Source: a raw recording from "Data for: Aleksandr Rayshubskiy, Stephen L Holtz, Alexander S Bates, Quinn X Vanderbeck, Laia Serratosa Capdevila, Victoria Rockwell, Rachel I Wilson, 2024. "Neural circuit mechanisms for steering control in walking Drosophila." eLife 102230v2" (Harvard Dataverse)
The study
The work concerns circuits for steering in walking flies. This part of the deposit holds 177 two-photon trials of the central complex, each 60.5 s, from four experimental and four control flies.

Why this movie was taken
It is one trial of that series (experimental fly 19, trial 33), not chosen for what it shows; it may be uneventful. From file labels, GCaMP6f is inferred in E-PG compass neurons, and the ATP-gated channel P2X2 in P-EN1 neurons, which puffs (presumably ATP) were meant to activate; controls seem to lack the P-EN1 driver. Top: green, inferred GCaMP6f; magenta, red detector, source unknown. Bottom: green dF/F of the same field, black-red-yellow-white for 0 to 1.0, relative to each pixel's 20th percentile. 250 frames, 0.2421 s apart, 0 to 60.5 s. Inferred puffs at 3.3, 34.6 and 48.2 s; dose and site not recorded. Each frame averages 3 volumes of 16 planes (nominal 5 µm step), so depths overlap. Smoothed, no motion correction: brain movement can change dF/F, and mottling in dim areas may be noise. Neuropil, orientation and pixel size are unknown; walking is not shown.

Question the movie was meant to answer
Does the green signal change over the trial, where, and does any change relate to the puff times?

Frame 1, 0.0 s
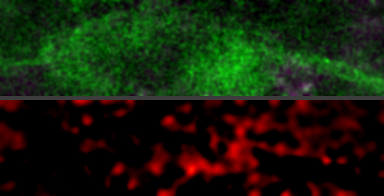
The E-PG compass neurons are probably already holding a heading signal, before the first inferred puff at 3.3 s. In other work, E-PG neurons form a ring-like network linking the ellipsoid body and protocerebral bridge. Local excitation and broad inhibition keep one sector of the ellipsoid body active as a calcium "bump", mirrored as repeating peaks in the bridge. P-EN1 neurons carry heading and turning signals from the bridge back to the ellipsoid body with an angular offset, so greater activity on one side pushes the bump around as the fly turns. Flies lack native P2X receptors, so ATP should depolarise mainly P-EN1 cells carrying P2X2, testing whether they can shift the E-PG bump without a real turn.

Here the E-PG processes, inferred from GCaMP6f, fill a broad arch with two diffuse lobes and thin lateral strands. One lobe is brighter, but resting brightness also reflects indicator level and the amount of neurite. The dF/F is more telling: a modest rise, roughly 0.3 to 0.5, clusters in and beside that lobe, while most of the other lobe sits near its own baseline. That fits localised activity, although scattered patches elsewhere may be noise, and one frame cannot exclude brain movement.

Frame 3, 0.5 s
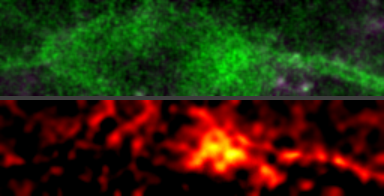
The E-PG neurons in the brighter lobe probably fire harder now, strengthening activity that was already concentrated there. GCaMP6f dF/F climbs from about 0.3-0.5 to 0.7-0.8 in the lobe's core, mostly in the last quarter-second, and the raw signal brightens in the same place. The other lobe gains only weak patches. This fits a bump growing in place, with local excitation reinforcing one group of E-PG cells while inhibition restrains the rest. A change in the fly's turning or sensory input could drive it, but neither is shown.

The first inferred puff is still almost 3 s away, so P-EN1 activation by ATP is not the cause; this rise is a measure of how much E-PG activity varies spontaneously. The lateral strand is less convincing: its dF/F rises as the strand and nearby spots shift in appearance, so brain movement may account for that part and may inflate the lobe's increase too.

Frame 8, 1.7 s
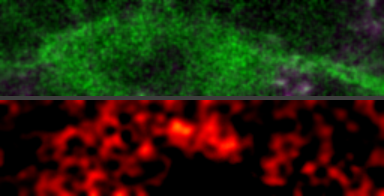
The E-PG cells in the brighter lobe complete a brief burst of activity and then quieten, still before the first inferred puff. Their GCaMP6f dF/F climbs to nearly 1.0 by about 1.0 s, holds near 0.9 at 1.2 s, then drops quickly to about 0.5 by 1.7 s, and the raw signal dims with it. GCaMP6f takes a few tenths of a second to decay, so firing probably fell soon after the peak.

As the burst fades, its focus slides out of the lobe's core toward the crest of the arch, and what remains is broken into patches there, while the other lobe gains weak, scattered signal of about 0.3-0.4. The bump may be moving on to neighbouring E-PG cells as it weakens, with the other cells partly released from inhibition. No compact new peak has formed, so a completed move is not established.

The landmarks settle by about 1.5 pixels over these 1.7 s, so the brain is moving slightly. That is far too little to explain a rise and fall this large, and it runs away from the crest, opposite to the slide of the activity.

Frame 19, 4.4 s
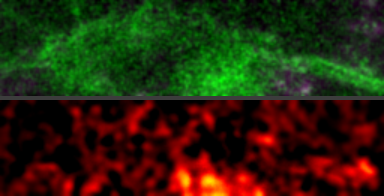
The E-PG network probably starts a new activity peak in response to the first inferred puff. The earlier burst dies out first: patches near the arch's crest and in the other lobe fade, and by 2.7-3.1 s no compact peak remains. By 3.6 s, within about half a second of the puff, dF/F jumps to about 0.9 in a compact spot on the field edge at the brighter lobe's inner margin, the side facing the other lobe, where it had been near zero. The spot holds at 3.9 s, dims to about 0.45 at 4.1 s, then returns broader at about 0.7 by 4.4 s.

The raw GCaMP6f signal at this site is flat from 2.2 to 3.1 s and climbs from 3.4 s, so the rise begins at the puff rather than before it. ATP-driven P-EN1 cells could excite E-PG cells here: P-EN activation is known to excite E-PG neurons, and P-EN cells contact offset sectors of the ellipsoid body (PMC5440168). The ring's inhibition would then favour the new group.

A startled turn at the puff is an alternative, and one event cannot exclude a spontaneous start. Landmarks move by less than about half a pixel, so sideways brain movement is an unlikely cause.

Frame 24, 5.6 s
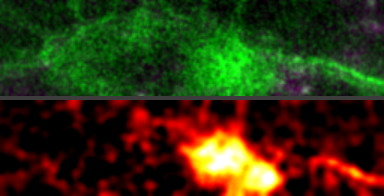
The E-PG activity that began at the brighter lobe's inner margin sweeps outward along the field edge and up into the lobe's core, growing as it goes. GCaMP6f dF/F fills the lobe's edge at about 0.9 by 4.6 s, changes little in strength until 5.1 s, then reaches the top of the display scale in the core by 5.6 s, so its true maximum is hidden. Meanwhile the inner margin falls from about 0.55 to near baseline and the side next to the lateral strand rises to about 0.75. Neighbouring E-PG cells therefore take over in order, rather than the same cells simply firing harder. The other lobe stays near baseline, as expected if ring inhibition permits one bump.

Sustained P-EN1 drive after the puff, now 2.3 s past, could push the bump this way through its angular offset, but an unseen turn could too. Landmarks barely move, so sideways brain motion is an unlikely cause. The adjacent lateral strand also rises, to about 0.4-0.6, probably because it carries neurites of the active E-PG cells or of cells driven with them.

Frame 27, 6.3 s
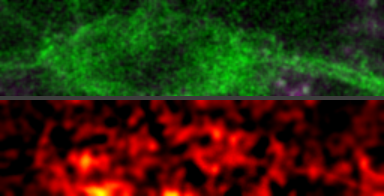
The E-PG cells in the brighter lobe lose their strong activity peak, and those in the other lobe begin to take over. The peak holds near the top of the dF/F scale until 5.8 s, then falls to about 0.85 by 6.1 s as its focus slides toward the crest of the arch, and collapses to scattered patches of 0.3-0.6 by 6.3 s. GCaMP6f dF/F in the other lobe, near baseline at 5.8 s, rises weakly at 6.1 s and reaches about 0.7-0.8 beside the field edge at 6.3 s, where raw signal also brightens. This fits ring inhibition letting one E-PG group win as another falls silent. The crest itself barely brightens, so it is unclear whether activity travels over the arch or jumps.

Continuing P-EN1 drive or a turn could cause it, 3 s after the puff. The drop is fast even for GCaMP6f, but raw signal falls in one lobe as it rises in the other while landmarks hold still, which movement alone would not easily produce. The new peak needs to persist before it counts as a bump.

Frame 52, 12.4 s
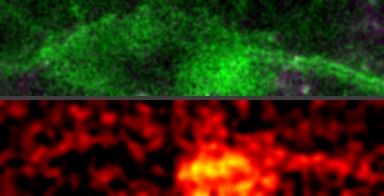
The E-PG network moves its activity peak to the other lobe, then returns it to the brighter lobe and keeps it there, which supports a single mobile bump. By 7.3 s the candidate peak has strengthened to the top of the dF/F scale at the field edge, while the brighter lobe's core falls to baseline. This opposite change is hard to explain by shared brain movement, and fits ring inhibition silencing E-PG cells away from the bump.

At 8.3 s weaker activity stretches along the field edge toward the brighter lobe's inner margin, and by 9.2 s that lobe reaches about 0.8-0.9. The bump therefore probably passes through neighbouring E-PG cells partly outside the field; an edge patch between the lobes at 6.3 s makes the earlier "jump" less certain too.

The peak then stays put, dipping to about 0.6-0.7 and recovering to 0.8 by 12.4 s. Such shifts 4-6 s after the puff could reflect lingering P-EN1 drive, but turning is equally possible.

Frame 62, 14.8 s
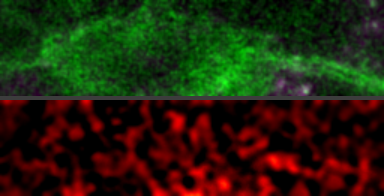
The E-PG cells in the brighter lobe fire one more strong burst, then lose their activity peak in two steps. GCaMP6f dF/F climbs from about 0.8 at 12.4 s to above 0.9 by 12.6-13.1 s and extends toward the lateral strand, recruiting neighbouring neurites. It falls to about 0.3-0.5 by 13.6 s, recovers to 0.6-0.7 in the same lobe at 14.1-14.3 s, and is almost gone by 14.8 s.

Unlike the switch at 6-7 s, no peak takes over in the other lobe, which shows only weak patches of up to about 0.5. The bump has probably weakened overall or moved to E-PG cells outside the field; in other work its amplitude drops when flies stop walking, but walking is not shown.

The rebound suggests a local bias persists briefly. At 10-11 s after the puff, with the next 20 s away, bursts this large show that the strength of activity in the lobe's core cannot by itself mark a response to ATP-driven P-EN1 input. The abrupt start at the inner margin just after the puff is not repeated here: this burst builds gradually from activity already present across the lobe.

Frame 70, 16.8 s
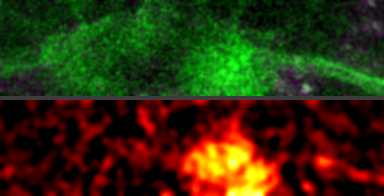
The E-PG cells in the brighter lobe rebuild their activity peak in two attempts, the second much larger than the first. At 15.1 s GCaMP6f dF/F jumps to about 0.7 along the field edge, then sinks to about 0.4-0.5 by 16.0 s. By 16.5 s a compact peak of about 0.7-0.8 fills the lobe's core, and by 16.8 s it has broadened and reaches about 0.9 at its brightest point. The raw signal brightens with it, while the other lobe stays near baseline.

Return to the same lobe without a peak in the other suggests that the loss at 14.8 s was a brief weakening rather than a move elsewhere. Local excitation probably re-amplified a lingering bias, perhaps helped by renewed walking or turning, which is not shown. The lateral strand brightens with the lobe, as in earlier bursts, so it probably carries neurites active together with these E-PG cells.

This burst comes 13 s after the puff, so direct P-EN1 drive is an unlikely cause.

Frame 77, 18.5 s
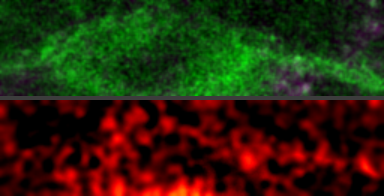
The E-PG cells in the brighter lobe sustain their burst for about a second, then fall quiet, and activity may be passing to neighbours nearer the other lobe. GCaMP6f dF/F stays at about 0.9-1.0 from 16.8 to 17.5 s, strongest in the core and at the margin facing the lateral strand, consistent with local excitation holding the bump in place. It shrinks to a core of about 0.8 by 18.0 s, drops to 0.4-0.5 by 18.2 s, and is mostly near baseline at 18.5 s.

At 18.5 s a new strip of about 0.5 appears along the field edge, from the lobe's inner margin toward the other lobe. Activity crossed here at 8.3 s, so the bump may be moving back the same way, but one frame cannot establish it.

The landmarks hold still through the fall, so E-PG firing probably did decrease. The lateral strand dims with the lobe, as expected if it carries neurites of the same or co-active cells. The puff, 15 s past, is an unlikely direct cause.

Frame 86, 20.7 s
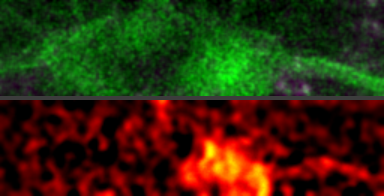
The E-PG network holds activity briefly between the lobes, then rebuilds its peak in the brighter lobe. The strip at the field edge concentrates into a spot of nearly 1.0 beside that lobe's inner margin at 18.7 s and about 0.8 at 19.2 s, so it was more than a one-frame flicker. At 18.7-19.0 s the lobe's core is at or below baseline, consistent with ring inhibition. The other lobe's edge gains only about 0.5, so the crossing suggested at 18.5 s was not completed in view.

The spot vanishes by 19.4 s. E-PG activity then spreads inward from the brighter lobe's field-edge side, weakly at 19.9 s, to about 0.5-0.6 at 20.4 s and 0.8 at 20.7 s. Local excitation probably amplifies a small, returning bias, though a turn could supply it.

Seventeen seconds after the puff, direct P-EN1 drive is unlikely.

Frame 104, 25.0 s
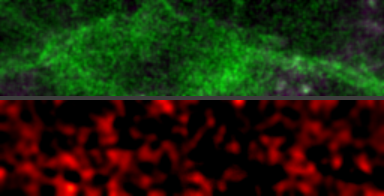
The E-PG cells in the brighter lobe go through another full cycle of weakening, regrowth and silence, with no puff near enough to drive it. Their GCaMP6f dF/F slips from about 0.9 at 21.2 s to 0.65 at 21.4 s and to 0.4-0.5 at the field edge by 22.1 s. It regrows along that edge to about 0.7 at 22.8 s, then forms a peak of about 0.9 in the core and on the lateral side at 23.3-23.6 s, while the edge below the core falls to near baseline. The active group has therefore probably shifted inward. A second focus toward the lateral strand may be a neighbouring set of E-PG neurites.

The lateral strand brightens about as much as in earlier bursts, to roughly 0.3, so it again follows the lobe. The peak fades to about 0.6 by 24.3 s and is gone at 25.0 s. The other lobe shows only patches of 0.4-0.5, too scattered to count as a bump.

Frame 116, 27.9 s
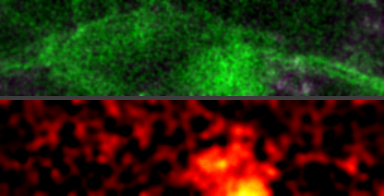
The E-PG cells in the brighter lobe stay quiet for about two seconds, then re-ignite and recruit neighbours. A weak arc of about 0.4-0.5 at 26.0-26.4 s does not build, so this first attempt fails. By 27.2 s GCaMP6f dF/F reaches about 0.6-0.7 across the lobe's core, and by 27.5 s it is near 0.75, with a second focus at the field edge on the side facing the lateral strand. At 27.9 s that outer focus stays strong while the core slips slightly, so the bump may be starting to shift outward. The other lobe stays near baseline, consistent with ring inhibition.

A slow start followed by a fast rise suggests that local excitation amplifies a bias once it is large enough, perhaps when the fly moves. Landmarks hold still and the lateral strand's dF/F barely rises, so brain movement is an unlikely cause. At 24 s after one puff and almost 7 s before the next, direct P-EN1 drive is unlikely.

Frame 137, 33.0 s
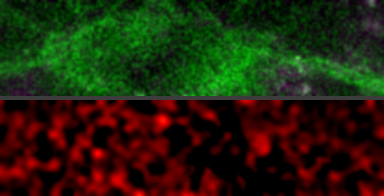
The E-PG cells in the brighter lobe fire one of their strongest bursts, rally once, then fall silent shortly before the second inferred puff. At 28.7 s the core and outer focus light up together, merging at the top of the GCaMP6f dF/F scale, so the outward shift I suggested at 27.9 s is not supported. Activity falls to about 0.7 by 29.4-29.9 s, partly at the inner margin of the field edge, and nearly vanishes for a moment at 30.1 s. By 30.6 s the core and outer focus are back at about 0.85, as if local excitation re-amplified a lingering bias.

The peak is gone by 31.3 s and has not returned at 33.0 s. A weak strip of about 0.3-0.5 runs along the field edge between the lobes at 31.5 s and the other lobe flickers to about 0.7 at 32.4 s, but neither lasts, so no takeover is established. The bump may have weakened, perhaps because the fly stopped walking, or left the field.

With the puff 1.6 s away, this is a low starting level, but spontaneous regrowth has followed such pauses before.

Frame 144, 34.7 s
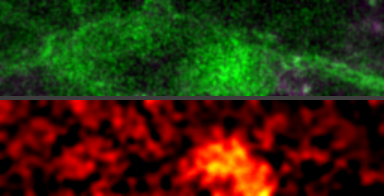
The E-PG cells in the brighter lobe re-ignite, and they start before the second inferred puff. Their core is near or below baseline at 33.3-33.5 s, then a weak focus of about 0.4-0.5 appears at the field edge on the lobe's inner side at 34.0 s. GCaMP6f dF/F spreads across the lobe by 34.3 s, strengthens at 34.5 s and reaches about 0.7-0.8 from the edge into the core at 34.7 s, with raw signal brightening too. This edge-first, accelerating growth resembles the spontaneous regrowth before 20.7 s, and probably reflects local excitation amplifying a small bias.

If 34.6 s is accurate, ATP cannot have initiated this burst. Within 0.1 s, ATP would have to reach P-EN1 cells, depolarise them and excite E-PG cells, so even the last step is probably mostly spontaneous. The lateral strand's dF/F stays low, making a depth shift an unlikely main cause. Any puff effect must now be judged against an already rising bump.

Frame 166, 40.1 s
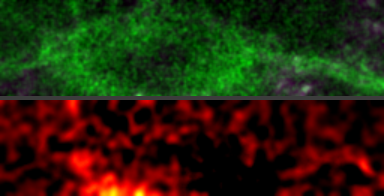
The E-PG network answers the second inferred puff by moving its activity back to the brighter lobe's inner margin and sweeping outward again, then bursts once more and switches to the other lobe. At 35.0-35.2 s, within half a second of the puff, GCaMP6f dF/F at the inner margin of the field edge leaps from about 0.1 to the top of the scale. The core, already rising beforehand, weakens in dF/F and raw signal at the same time. Activity then climbs back into the core by 36.1-36.4 s as the inner margin fades. Because this start interrupts a burst already under way and repeats the place and order seen after the first puff, P-EN1 excitation of E-PG cells at an angular offset is a good candidate, although a puff-triggered turn would look similar.

Activity falls to about 0.3-0.5 by 37.4 s, then rebuilds to about 0.9-1.0 in the core at 38.6-39.1 s. By 40.1 s that core is at or below baseline, while about 0.75 appears at the field edge on the other lobe's inner side, with a weaker focus deeper in that lobe. Opposite changes fit one bump with ring inhibition. The switch comes 5.5 s after this puff, against 3 s after the first, so it is too late and too variable to be a simple direct effect, and the new peak must persist.

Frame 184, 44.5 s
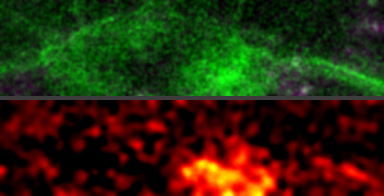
The E-PG network completes its shift to the other lobe, falls quiet there, then rebuilds its peak in the brighter lobe. The candidate peak of 40.1 s does persist: GCaMP6f dF/F reaches about 0.9 at 40.3-41.1 s while the brighter lobe's core drops below baseline, as one bump with ring inhibition predicts. The peak retreats to the field edge at 41.3-41.6 s, where a weak strip of 0.3-0.4 stretches toward the brighter lobe's inner margin, and by 42.3 s neither lobe holds one.

A weak edge focus of 0.3-0.5 at 43.0 s becomes a broad 0.5-0.6 at 43.7 s and 0.8-0.9 at 44.5 s, probably by local excitation. The strip had faded a second or more before this regrowth, unlike the crossing at 8.3 s, so the bump either crossed partly outside the field or faded and re-formed.

Both strong excursions to the other lobe followed a puff, but by seconds, with unequal delays and returns (about 6 and 9 s). Delayed P-EN1 influence is possible; turning remains an alternative.

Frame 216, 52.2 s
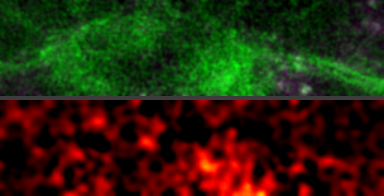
The E-PG cells in the brighter lobe lose one burst, fall quiet, then answer the third inferred puff with the same inner-to-outer sweep seen after the other two. GCaMP6f dF/F narrows toward the lobe's lateral side at 45.7 s, while patches of 0.4-0.5 appear in the other lobe, but by 47.1 s neither holds a peak. At 48.4 s only a weak 0.3-0.5 lines the field edge. At 48.6 s, within half a second of the puff, the inner margin jumps to about 0.8 and then to the top of the scale at 48.8 s. Activity spreads into the core by 49.6 s and is strongest on the lateral side by 50.3 s, when the inner margin is back at baseline. It nearly vanishes by 51.3 s and recovers only to about 0.6 by 52.2 s.

The place, latency and order now match across all three puffs, and in the puff-free stretch the inner margin never reached this level so abruptly. That fits P-EN1 cells exciting E-PG cells at an angular offset and pushing the bump round, although a turn triggered by each puff could do the same. Landmarks shift by about 1-1.5 pixels at this puff, so movement may inflate the signal slightly, but far too little to create the sweep. Four seconds after the puff, no switch to the other lobe is visible.

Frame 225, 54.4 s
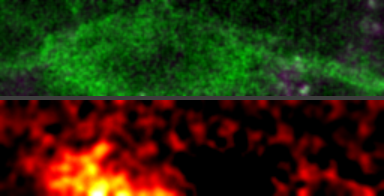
The E-PG network rebuilds its peak in the brighter lobe, then switches abruptly to the other lobe about 6 s after the third inferred puff. GCaMP6f dF/F there fades to about 0.3-0.4 at 53.0 s, re-ignites at about 0.8 on the inner side at 53.5 s and spreads through the core by 53.7 s. It weakens to 0.6-0.7 at 53.9 s, while the other lobe gains edge patches of 0.4-0.5. By 54.4 s that lobe reaches the top of the scale and the brighter lobe's core is below baseline, the exchange expected when ring inhibition permits one bump. Raw signal rises in one lobe as it falls in the other, with landmarks nearly still, so brain movement is an unlikely cause.

Strong takeovers have now followed all three puffs, after roughly 3-6 s, and none occurred in the long puff-free stretch. They come well after the sweep that starts within half a second of each puff, so they look like a later consequence, perhaps through turning or as the displaced bump moves on round the ring. Three events cannot exclude chance, and the new peak must persist.

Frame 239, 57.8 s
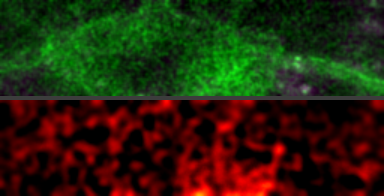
The E-PG network holds its activity peak in the other lobe for about a second, lets it fade toward the field edge, then begins rebuilding in the brighter lobe. The switch at 54.4 s was real: GCaMP6f dF/F stays near 0.9 at 54.9-55.2 s, falls to about 0.6 at 55.6 s, and survives at 56.1 s mainly as an edge focus of about 0.8 on that lobe's inner side. The brighter lobe's core stays below baseline throughout and remains there at 56.6 s, when neither lobe holds a peak. The bump may therefore have left the field while still inhibiting those cells, rather than vanishing.

Inhibition has probably eased by 57.3 s, and at 57.8 s the brighter lobe's edge reaches 0.5-0.7, first toward its inner margin. Activity thus leaves the other lobe and returns by the sides that face each other, as in the crossing at 8.3 s, which fits one bump travelling along the field edge or just beyond it.

This return begins about 9 s after the puff, close to the second puff's sequence. A transient, indirect P-EN1 effect remains plausible, but turning could produce the same excursion.

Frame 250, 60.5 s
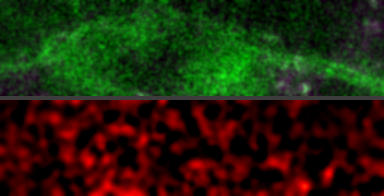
The E-PG cells in the brighter lobe start to rebuild their activity peak, but this attempt fails before it becomes a full burst. GCaMP6f dF/F spreads from the field edge into the lower core at about 0.6-0.75 by 58.1-58.3 s, then declines to scattered 0.3-0.4 by 59.5 s, so local excitation probably did not outweigh inhibition. At 60.0 s the core is at or below baseline, and only weak patches return by 60.5 s. The other lobe gains about 0.4-0.5 along its field edge at the end, too little and too late to call a takeover. The bump may be weak or outside the field.

Over the whole trial, E-PG activity waxed and waned spontaneously, mostly in the brighter lobe, so burst size does not single out the puffs. The place and order do: within half a second of each puff, activity leapt up at that lobe's inner margin and swept outward through the core over the next 1-2 s. Takeovers by the other lobe followed later, about 3-6 s after each puff. P-EN1 drive that displaces the bump is the simplest reading of the sweep, but a puff-triggered turn cannot be excluded without walking data.

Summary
E-PG compass neurons form a ring-like network. In other work, local excitation and broad inhibition keep one group active as a heading "bump", and P-EN1 cells shift it when the fly turns. Here GCaMP6f dF/F usually peaked in the brighter lobe, already bursting at about 1.0 s, before any puff. Bursts then rose, faded and regrew, with peaks near 5.6, 13.1, 17, 20.7, 23.3, 28.7, 30.6, 36.1, 38.6, 44.5, 49.6 and 53.7 s. Many came far from a puff, so the network probably re-amplifies small biases on its own. Each puff, however, was followed within about half a second (3.6, 35.0 and 48.6 s) by an abrupt peak at this lobe's inner margin, which swept outward into the core over 1-2 s. Three times a strong peak later formed in the other lobe, at about 6.3-7.3, 40.1-41.1 and 54.4-55.2 s, while the brighter lobe's core fell to or below baseline. That exchange fits one mobile bump. Activity regrew in the brighter lobe each time, but the last attempt failed, leaving weak patches at 60.5 s. Landmarks moved by about 1.5 pixels at the start and during the third puff and little otherwise, and the red landmarks' brightness did not follow the bursts, so movement explains little of this.

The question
Largely yes. The GCaMP6f signal changes as repeated bursts in the brighter lobe and three takeovers by the other lobe, and part of this is tied to the puffs. Burst size does not identify them: one burst preceded the first puff, several filled the puff-free stretch, and one was already rising before 34.6 s. The site and order do. After all three puffs activity jumped to the inner margin and swept outward, even pulling it away from the core at 35.0 s; the three changes resemble each other more than those at any shifted set of times. Another trial of this fly shows a similar jump toward this lobe after each of four puffs. Of two control flies checked, one trial had no consistent puff response and one had a weak, less consistent rise. P-EN1 cells exciting E-PG cells at an offset is therefore the leading explanation (P-EN activation excites E-PG cells in other work, PMC5440168), but a turn evoked by the puff would look alike. The takeovers, about 3, 5.5 and 6 s after the puffs, are more loosely linked: a trial of this fly without puffs also contains one weaker takeover.

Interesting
1. The puff response starts at nearly the same place and moves the same way each time, whether the lobe was silent (3.3 s), already bursting (34.6 s) or weakly active (48.2 s). A drive that pulls the bump to a fixed sector and then rotates it would do this. Confidence is fairly high for the pattern, moderate for P-EN1 as the cause. Image P-EN1 cells and walking during puffs, and compare all trials and controls.

2. The takeovers last about the same time: the brighter lobe regains activity roughly 3-3.5 s after each begins, although the delay from the puff varies. The compass may return to a preferred heading, or the fly may make stereotyped turns. Confidence is low, with three events. Compare takeover durations with turning across trials.

3. The brighter lobe sometimes falls silent with no lasting peak elsewhere (31.3-33.0 and 47.1 s). Bump amplitude may drop when walking stops, or the bump may leave the field. The pauses are fairly certain, their cause is not. Image the whole ring or bridge while recording walking.

